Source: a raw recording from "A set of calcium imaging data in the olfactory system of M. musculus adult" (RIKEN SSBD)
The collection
Two-photon GCaMP imaging in living adult mice of sensory neurons, their axon terminals in olfactory bulb glomeruli, and mitral/tufted cells. It compares activity during nasal airflow and during odors at several dilutions.

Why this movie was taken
It is one trial of a concentration series that includes butyric acid, 'Hex' and blank trials. The mouse is tracheotomized, with artificial sniffing (one cycle per 0.6 s, inferred). GCaMP3 reports calcium in mitral/tufted cells, probably their dendrites in glomeruli. Odor: butyric acid 1:100; onset inferred at about 55 s, not recorded; offset not given. Both panels show the same 509 x 24 µm strip (0.66 µm per pixel). Top: fluorescence in gray, lightly smoothed. Bottom: dF/F against the mean of 48-53 s: black no change, red +30%, yellow +80%, white +150% or more, blue -25%, cyan -50%. There are 207 frames, 0.106 s apart, each the mean of 3 scans, covering 48.0-69.8 s of a 73 s recording. The dF/F is blurred by 4 µm, detector offset is not subtracted, and motion and bleaching are uncorrected. No structures are labelled.

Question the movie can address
Does fluorescence in this strip change around the inferred odor time, and if so where, when and in which direction?

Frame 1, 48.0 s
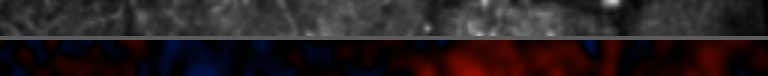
Mitral and tufted cells, the bulb's output neurons, report their calcium here through GCaMP3. Each typically sends one apical dendrite into a single glomerulus, where axons of sensory neurons sharing one odorant receptor release glutamate onto its tuft. Juxtaglomerular interneurons shape that drive, and action potentials and synaptic input both admit calcium. The strip probably crosses several glomeruli: patches of fine neuropil, the brightest roughly 100 µm across, are set off by darker gaps that may be periglomerular cell bodies or vessels, and thin processes run through the dimmer tissue.

Because the mouse breathes through a tracheal tube, artificial sniffing sets nasal airflow, and airflow alone can excite some sensory neurons mechanically. Butyric acid, due at about 55 s, will test which glomerular territories are excited, inhibited or left unaffected.

The network is already active before odor, but only slightly. Calcium in the brightest patch stands about 8% above its own 48–53 s mean, reaching 15% in places, with a weaker rise in the neuropil beyond it, while one dimmer territory lies slightly below its mean. Such coherence across a patch suggests shared glomerular input, perhaps one phase of the sniff cycle or spontaneous bursting; a single frame cannot separate these from slow drift or tissue motion.

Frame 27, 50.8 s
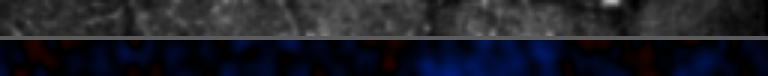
Before odor, the mitral/tufted network pulses gently at the pace of the artificial sniff. Calcium in the brightest glomerular patch peaks near 48.1, 48.6, 49.2, 49.8 and 50.4 s, each time about 5–9% above its mean, and falls 3–6% below it in between; 50.8 s catches one of these troughs. The even 0.6 s spacing makes slow drift or irregular bursting an unlikely explanation for the initial rise.

Airflow-driven receptor input, shaped by juxtaglomerular inhibition, probably paces these swings; in other mice, calcium in receptor axons also locks to the sniff (PMC7378796). GCaMP3's slow kinetics would blunt each pulse. The other territories follow the same rhythm with only 1–2% amplitude, and they do not all peak together: the mid-strip and far territories lead the patch slightly and the neighbour of the end territory follows by about 0.1 s. Different receptor sensitivities to airflow could set these sizes and delays. The tissue itself barely moves, although a small shift in depth cannot be excluded. An odor response must outlast or exceed this baseline rhythm.

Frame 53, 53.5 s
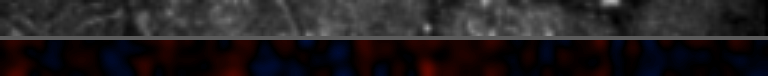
The mitral/tufted network continues its sniff-paced rhythm before odor, with no lasting change in calcium. The brightest glomerular patch peaks about every 0.6 s, near 51.0, 51.6, 52.2, 52.8 and 53.4 s, at 4–8% above its mean, and sinks about 6–7% below it between peaks. Its swings are two to four times larger than those of the other territories, perhaps because its receptor neurons are more airflow-sensitive.

Rhythmic receptor input, followed by fading drive or juxtaglomerular inhibition, could produce this pattern. Each territory keeps its own timing from cycle to cycle, and the strong rhythm ends at the patch's border. A lateral shift of the whole tissue would not readily do that, and structures move by only about 0.1 µm, so calcium is the likelier source; slight movement in depth could still contribute. Butyric acid must therefore produce a change that persists across these cycles, not merely another upswing.

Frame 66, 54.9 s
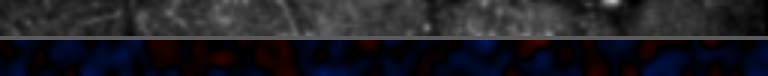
The mitral/tufted network shows no sustained calcium change by 54.9 s, just before the inferred odor time. Its sniff-paced swings continue, at most about 7% either side of the mean in the brightest glomerular patch and 1–4% elsewhere.

The dip at 53.7 s is an ordinary trough of this rhythm. Nearly all territories fall together, the brightest patch most strongly, to about 6% below its mean, and it is back slightly above its mean by 53.9 s. The same fall and recovery repeat near 54.3 s, one sniff later, while structures keep their position and sharpness. GCaMP3 can therefore follow each sniff here, because the swings are small and do not require the calcium signal to clear completely.

Territories share the 0.6 s period but peak up to 0.15 s apart, which fits receptor populations driven by airflow with different delays. A butyric acid response should persist within a glomerular territory beyond several of these cycles, or clearly exceed their size.

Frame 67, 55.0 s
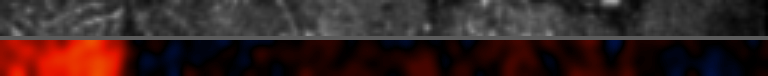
The mitral/tufted dendrites of one glomerular territory have abruptly switched on, almost certainly the start of the butyric acid response. Calcium in the territory at the end of the strip jumps from slightly below its mean to about 20–40% above it within 0.1 s. The rise fills at least 85 µm of neuropil, cut off by the field edge, and stops sharply at the dark gap bordering it.

Such a fast, uniform rise suggests a synchronous volley of glutamate from receptor axons sharing one receptor type. Dendritic coupling and glutamate spillover, known from other bulb studies, probably help recruit sister cells together. The territory's fine processes also brighten.

Tissue movement is unlikely, because neighbouring structures stay sharp and change only within their baseline range. The brightest patch, the most variable before odor, barely responds, so this selectivity does not follow baseline fluctuation. Whether the activation persists across sniffs remains to be seen.

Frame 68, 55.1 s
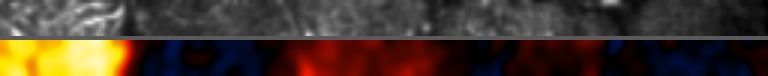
The butyric acid response is building steeply in the end glomerulus. Calcium across its mitral/tufted dendrites climbs from about 30% to roughly 65–125% above the mean within 0.1 s, and its curved processes now stand out sharply. Continued receptor-axon glutamate release and dendritic spiking probably drive this, although GCaMP3 binds calcium slowly enough that part of the climb may be the indicator catching up.

A second territory, about 90 µm wide and near mid-strip, is joining. Its neuropil rises broadly by about 10–20%, with a stronger spot at its near edge. This is small, but its pre-odor swings stayed within about 3% of its mean, so it already exceeds the baseline rhythm. Receptors less sensitive to butyric acid could deliver weaker or later input there.

The territory between them stays at or slightly below its mean, so activation is not simply spreading to the nearest neighbour. That fits separate receptor inputs. Its faint dip is too small to establish lateral inhibition.

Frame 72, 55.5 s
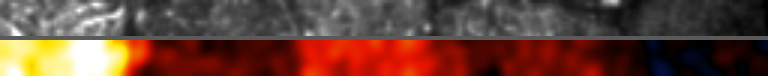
Butyric acid is now driving mitral/tufted dendrites in two separate glomerular territories with different strength. In the end glomerulus, calcium stops climbing by about 55.3 s and holds near 120–135% over its mean, with its inner part reaching 150% or more. Its processes stay sharp. Sustained receptor input or GCaMP3's slow decay could hold this plateau, which has lasted less than one 0.6 s sniff.

The mid-strip response is now convincing: its neuropil reaches about 25% by 55.3 s, eases slightly, then reaches roughly 30% at 55.5 s, within well-defined borders. Its receptors probably bind butyric acid less effectively, giving weaker, slower drive.

Just across the gap from the end glomerulus, a small round structure brightens after 55.2 s, perhaps a juxtaglomerular cell recruited late, though light spreading from the glomerulus may contribute.

The territory between the two lifts from about 2% to 10–20% in the last 0.1 s, several times its pre-odor swing, so it may be starting to respond. The previously brightest patch stands about 12–13% above its mean at 55.4–55.5 s, just beyond its largest pre-odor peak; this could be a brief excitation or an unusually strong sniff pulse.

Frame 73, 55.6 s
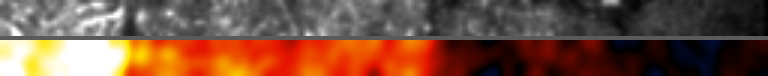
Butyric acid now clearly recruits a third glomerular territory, the one between the two already active. Calcium in its mitral/tufted dendrites jumps from about 10–20% to roughly 30–65% above the mean within 0.1 s. Its spots and processes stand out more clearly without shifting position. The gap beside the end glomerulus remains dark, and the rise spans the whole territory, so light spreading from that glomerulus is unlikely to explain it.

The mid-strip territory climbs to about 40%, and more of the end glomerulus passes 150%. This joint step comes 0.6 s after the first onset, matching one artificial sniff. A second inhalation probably delivers more odorant, enough to engage less sensitive receptors, although slower circuit excitation could also delay recruitment. The middle territory's small lift 0.1 s earlier now looks like the foot of this late response, if it lasts.

The previously brightest patch, beyond a sharp border, is already easing from about 13% to 8%. Its pulse is fading while the other three build, so selectivity remains.

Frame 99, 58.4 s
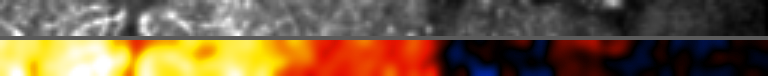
Butyric acid is now holding three glomerular territories active across several sniffs, and latency does not predict strength. The middle territory, last to join, overtakes the mid-strip one by 55.7 s and peaks near 120% at 56.4 s; the mid-strip territory peaks near 65% at 56.4–57.0 s and then weakens. Late recruitment therefore need not mean low receptor sensitivity; slow excitation or early inhibition could also delay a strong response.

Every 0.6 s sniff now moves calcium strongly. The end glomerulus swings between about 95% and 140%, the middle territory between about 60% and 120%, nearly together, while the mid-strip territory peaks slightly earlier. Pulsed receptor input on top of drive that GCaMP3 cannot clear between sniffs would produce this.

The small round structure across the gap now appears as part of a curved process, probably a dendrite of the middle territory, although the tissue has shifted 1–2 µm by 58.2 s.

The previously brightest patch averages only 1–3% below its mean, but it now peaks roughly a quarter-second after the end glomerulus, where before odor the two rose together. Sniff-paced lateral inhibition might do this, as might the shift. Beyond it, the far territory's small baseline rhythm almost disappears.

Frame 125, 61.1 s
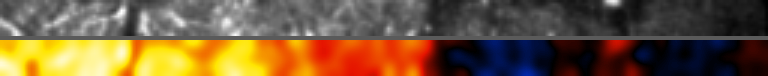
Butyric acid responses are now sustained in the three activated glomerular territories, about ten sniffs after onset, with strong sniff pacing and slow decay. Mitral/tufted calcium in the end glomerulus swings between about 95% and 128% with every 0.6 s sniff, and the middle territory between about 60% and 100%, so pulsed receptor input still reaches both. The middle territory's peaks have fallen from about 120% soon after onset to below 100%, and the mid-strip territory, swinging between about 28% and 45%, has lost roughly a third of its early level. Receptor adaptation or growing inhibition could cause this decline.

Beyond the sharp border, the previously brightest patch dips about 6% below its mean at each trough and returns to near it between troughs. Its average lies only about 3% low, so odor-evoked inhibition is not established; motion, bleaching or reduced tonic drive would suffice.

The tissue does move here, with brief jumps of 2–3 µm near 58.9 and 60.4 s and a return close to its original place by 60.9 s. Small bright spots rise and fall with these jumps. The tissue just beyond the patch nevertheless keeps a weak 5–8% elevation after the return, so some of it may be real, weak excitation.

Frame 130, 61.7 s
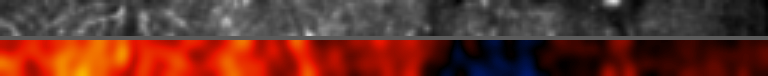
The mitral/tufted response to butyric acid is now collapsing in all three activated territories, probably because odor delivery has stopped. The end glomerulus and middle territory still hold about 80–100% above their means at 61.2 s, then fall together to roughly 40% and 30% by 61.7 s. The weaker mid-strip territory drops to near 20%; it peaks slightly earlier in each sniff, so its dip at 61.2–61.4 s is not an earlier response end.

The end glomerulus falls through its usual sniff trough by 61.4 s and keeps falling where the next upswing was due, so this exceeds the sniff modulation. Structures keep their position, making tissue movement unlikely. Halving in about 0.4 s fits loss of receptor glutamate, with dendritic calcium clearance and GCaMP3 unbinding setting the pace.

As excitation ends, the far territory switches on weakly. Its calcium rises from near its mean to about 7% above it within 0.2 s, across the whole territory, larger than any swing it showed before. It could be rebound from inhibition or a change of airflow as delivery ends; a blank trial shows a smaller, later rebound in the same territory, favouring a part for airflow.

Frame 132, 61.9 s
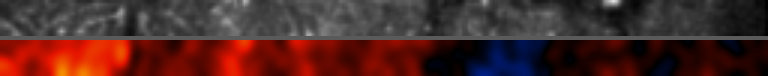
The odor-evoked excitation keeps draining away, and the middle territory is now losing it faster than the end glomerulus. Calcium in the middle territory's dendrites falls from about 30% above its mean to roughly 15% in 0.2 s, reaching about 10% beside the dark gap, while the end glomerulus eases only from about 40% to 30%. The gap again divides two distinct levels. The mid-strip territory drifts down to about 15%.

The decline has now lasted about one 0.6 s sniff with no upswing, which strengthens the case that butyric acid has been withdrawn. Last to join and quicker to leave, the middle territory may need stronger odor drive, or receive more inhibition, than its neighbour. Structures hold their place, so tissue movement does not explain the difference.

The far territory keeps part of its new rise, slipping from about 7% to 3–4%; a swing of that size could be the sniff rhythm returning to it. The previously brightest patch sits about 4% below its mean, within its ordinary sniff swing, so no separate inhibition is evident there.

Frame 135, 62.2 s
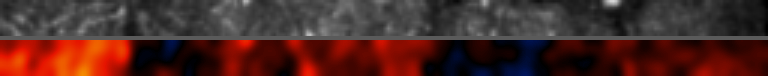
The end glomerulus has stopped losing calcium while the middle territory empties almost completely, so their mitral/tufted dendrites no longer share one course. The end glomerulus bottoms near 29% above its mean at 62.0 s and stands at about 35% at 62.2 s. After halving in about 0.4 s, this pause and slight turn are hard to explain by slow GCaMP3 unbinding alone. Its dendrites probably still receive some drive, from lingering butyric acid carried by the sniff or from persistent receptor firing.

The middle territory sinks from about 15% to 7% overall and to near its mean beside the gap. Weaker residual input or stronger inhibition there could explain this. The mid-strip territory dips to about 10% and returns to 15%, an upswing timed like its sniff pulses.

The far territory climbs again, to about 9% above its mean. Its dip at 61.9–62.0 s and renewed rise lie about half a second from the first peak, as sniff-paced input would. The previously brightest patch swings from about 4% below its mean to 3% above and back, its usual sniff range, so it shows no inhibition to be lifted.

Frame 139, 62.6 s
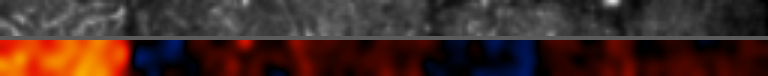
The end glomerulus is regaining calcium while the other two butyric acid responders settle toward rest. Its mitral/tufted dendrites climb from about 34% to roughly 47% above their mean, mostly after 62.4 s, and their processes keep the same shape. A rise needs fresh calcium entry, so this strengthens the case for remaining drive over slow GCaMP3 unbinding. A sniff carrying leftover odorant to sensitive receptors, or receptor firing that outlasts the odor, could supply it; one small upswing cannot show sniff pacing.

The mid-strip territory loses most of its residual signal, falling from about 15% to 7%, and the middle territory stays near its mean, slightly below beside the gap. Neither shares the upswing, so the remaining drive seems specific to the end glomerulus.

The far territory stays raised by about 3–7%, so its switch at the end of the response is lasting rather than one pulse. The previously brightest patch dips about 5% below its mean at 62.3–62.5 s, then partly recovers, within its usual sniff swing; renewed inhibition is not established.

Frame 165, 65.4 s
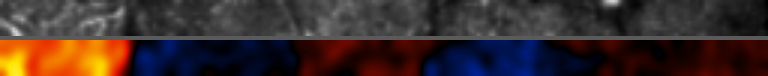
The end glomerulus is holding a sustained, sniff-paced response of its own, while the other two butyric acid responders stay near rest. Calcium in its mitral/tufted dendrites climbs to about 67% above their mean at 63.3 s, then swings between roughly 45% and 68% every 0.6 s, averaging about 58% near 65 s. My note of a collapse in all three territories therefore holds only partly: this one dipped and then settled at a lower level, now lasting over six sniffs. As the earliest responder, it may have the most sensitive receptors, still driven by lingering odorant; prolonged receptor or dendritic firing could also sustain it. Its pulses now come about 0.2 s later in the sniff than during the strong response, so the drive has probably changed, not merely weakened.

The middle territory drifts to about 4% below its mean, and its sniff rhythm shrinks to about a quarter of its pre-odor size. Bleaching alone would not remove a rhythm, so lost input or inhibition after strong excitation is likelier. The mid-strip territory keeps a weak 3–15% elevation.

The far territory stays about 6% raised, with a clear rhythm. The previously brightest patch averages about 4% low, rising and falling in step with the end glomerulus, which does not suggest that this glomerulus inhibits it.

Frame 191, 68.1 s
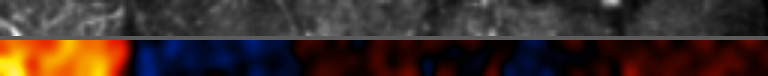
The end glomerulus is still driven about 13 s after onset, but the drive is slowly fading. Calcium in its mitral/tufted dendrites keeps pulsing every 0.6 s; its peaks slip from about 67% above their mean near 65.7 s to 57% at 68.1 s, its troughs from about 50% to 40%, and its sniff average from roughly 58% to 49%. The apparent match between 65.4 and 68.1 s compares a trough with a peak. Pulses that recur with each sniff mean nasal airflow still paces input, whether it carries lingering odorant or modulates receptors or dendrites that keep firing.

The previously brightest patch pulses in step with it, between about its mean and 8% below, averaging 3–4% low. This shared timing resembles the state before odor and gives no sign of inhibition from the end glomerulus. Structures move by only about 0.1 µm, so lateral motion adds little.

The middle territory stays about 4% low with hardly any rhythm, while the mid-strip territory stays about 5% raised and the far territory about 4–5% raised, so uniform bleaching is unlikely to explain the deficit alone. Lingering inhibition or lost receptor drive is possible.

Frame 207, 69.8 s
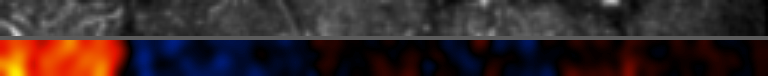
The end glomerulus remains active about 15 s after onset, with its mitral/tufted dendrites still about 40% above their mean at 69.8 s, below the 57% of 68.1 s.

Its calcium pulses with the 0.6 s artificial sniff: peaks near 68.1, 68.7 and 69.4 s, troughs near 68.4, 69.1 and 69.6 s, and another upswing at 69.8 s. Peaks and troughs both step down, so the sustained drive is fading as the rhythm continues. The previously brightest patch follows nearly the same sequence, while the mid-strip territory peaks about 0.2 s later.

Sniff-paced input reaching glomeruli in different phases explains this best. Movement from ventilation would have to give each territory its own timing, and structures shift laterally by only about 0.1 µm; slight movement in depth could still add to it, especially where a bright spot in the patch fades and returns. The sustained elevation remains the firmest evidence of continuing drive.

The middle territory stays about 5% low and almost without rhythm through these swings, so lost receptor drive or inhibition is likelier than bleaching alone. The far territory's late elevation has shrunk to about 3%.

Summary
Mitral and tufted cells receive glutamate from receptor axons in glomeruli, and juxtaglomerular circuits shape that drive; GCaMP3 reports the resulting dendritic calcium. From 48.0 to 54.9 s, calcium pulsed with the 0.6 s artificial sniff, by up to 9% in the brightest patch and less elsewhere. At 55.0 s the end glomerulus switched on, rising about 30% within 0.1 s and passing 120% by 55.2 s. The mid-strip territory joined at 55.1–55.3 s and the middle territory between them at 55.5–55.6 s, one sniff after onset. The middle territory then overtook the mid-strip one, peaking near 120% against 65%. All three stayed active and strongly sniff-modulated until about 61.3 s, then fell together, probably because butyric acid was withdrawn. Their courses then separated: the middle territory was near its mean by 62.6 s and later sat 4–5% below it with its rhythm nearly gone, the mid-strip territory kept a weak residue, and the end glomerulus dipped to about 30%, recovered to nearly 60%, and faded to about 40% by 69.8 s. Beyond a sharp border, the brightest patch showed only a brief 13% pulse at 55.4–55.5 s. The far territory lost its rhythm during odor and rose about 7% as the response ended.

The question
The movie answers clearly that fluorescence changes at the inferred odor time, where, and in which direction. Three adjoining territories, covering just over half the strip, increase: the end glomerulus at 55.0 s, the mid-strip territory from 55.1 s and the middle territory from 55.5 s. The 58.4 s frame shows all three well above baseline, with the brightest patch and far territory near their means. By 62.2 s only the end glomerulus remains strong, and at 69.8 s it still does. The far territory's small increase at 61.6 s marks the end of stimulation rather than its start. Decreases are answered only partly: averaged over sniffs they are 3–5%, about as large as slow drifts in the blank trial. Attribution to butyric acid is fairly well supported, because a blank trial of the same territories shows no abrupt switch and only about a 10% rise in the end glomerulus. It remains partial, since onset and offset were not recorded, and the trial labelled 1:8100 shows the end glomerulus responding similarly but a strong response in the brightest patch rather than the middle territory. Percentages understate true changes, because detector offset was not subtracted.

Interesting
1. Latency did not predict strength: the middle territory joined last but outgrew the mid-strip one. Early inhibition or slow excitation could delay it. I am confident of the order in this trial, not the mechanism. Repeating trials with jittered odor onset relative to the sniff, while imaging receptor axons, would test it.

2. The end glomerulus kept receiving input or firing for more than 8 s after the shared fall, with a dip, a recovery and continued 0.6 s pulses that came about a quarter-second later in the sniff. The trial labelled 1:8100 repeats this course, so the persistence is firm; its source is not. Lingering odorant, persistent receptor activity or prolonged dendritic excitation could sustain it. Recording odor concentration, stopping nasal airflow after offset and imaging receptor terminals would separate these.

3. After its strong response, the middle territory sat 4–5% low and its sniff rhythm shrank to about a quarter, while the far territory rose. In the blank trial the middle territory kept its rhythm. Bleaching does not remove a rhythm, so lost receptor drive or lasting inhibition is likelier, with moderate confidence. The far rise is smaller and later in the blank, so airflow at the end of delivery may contribute. Recording nasal airflow and blocking GABA receptors locally would test both.

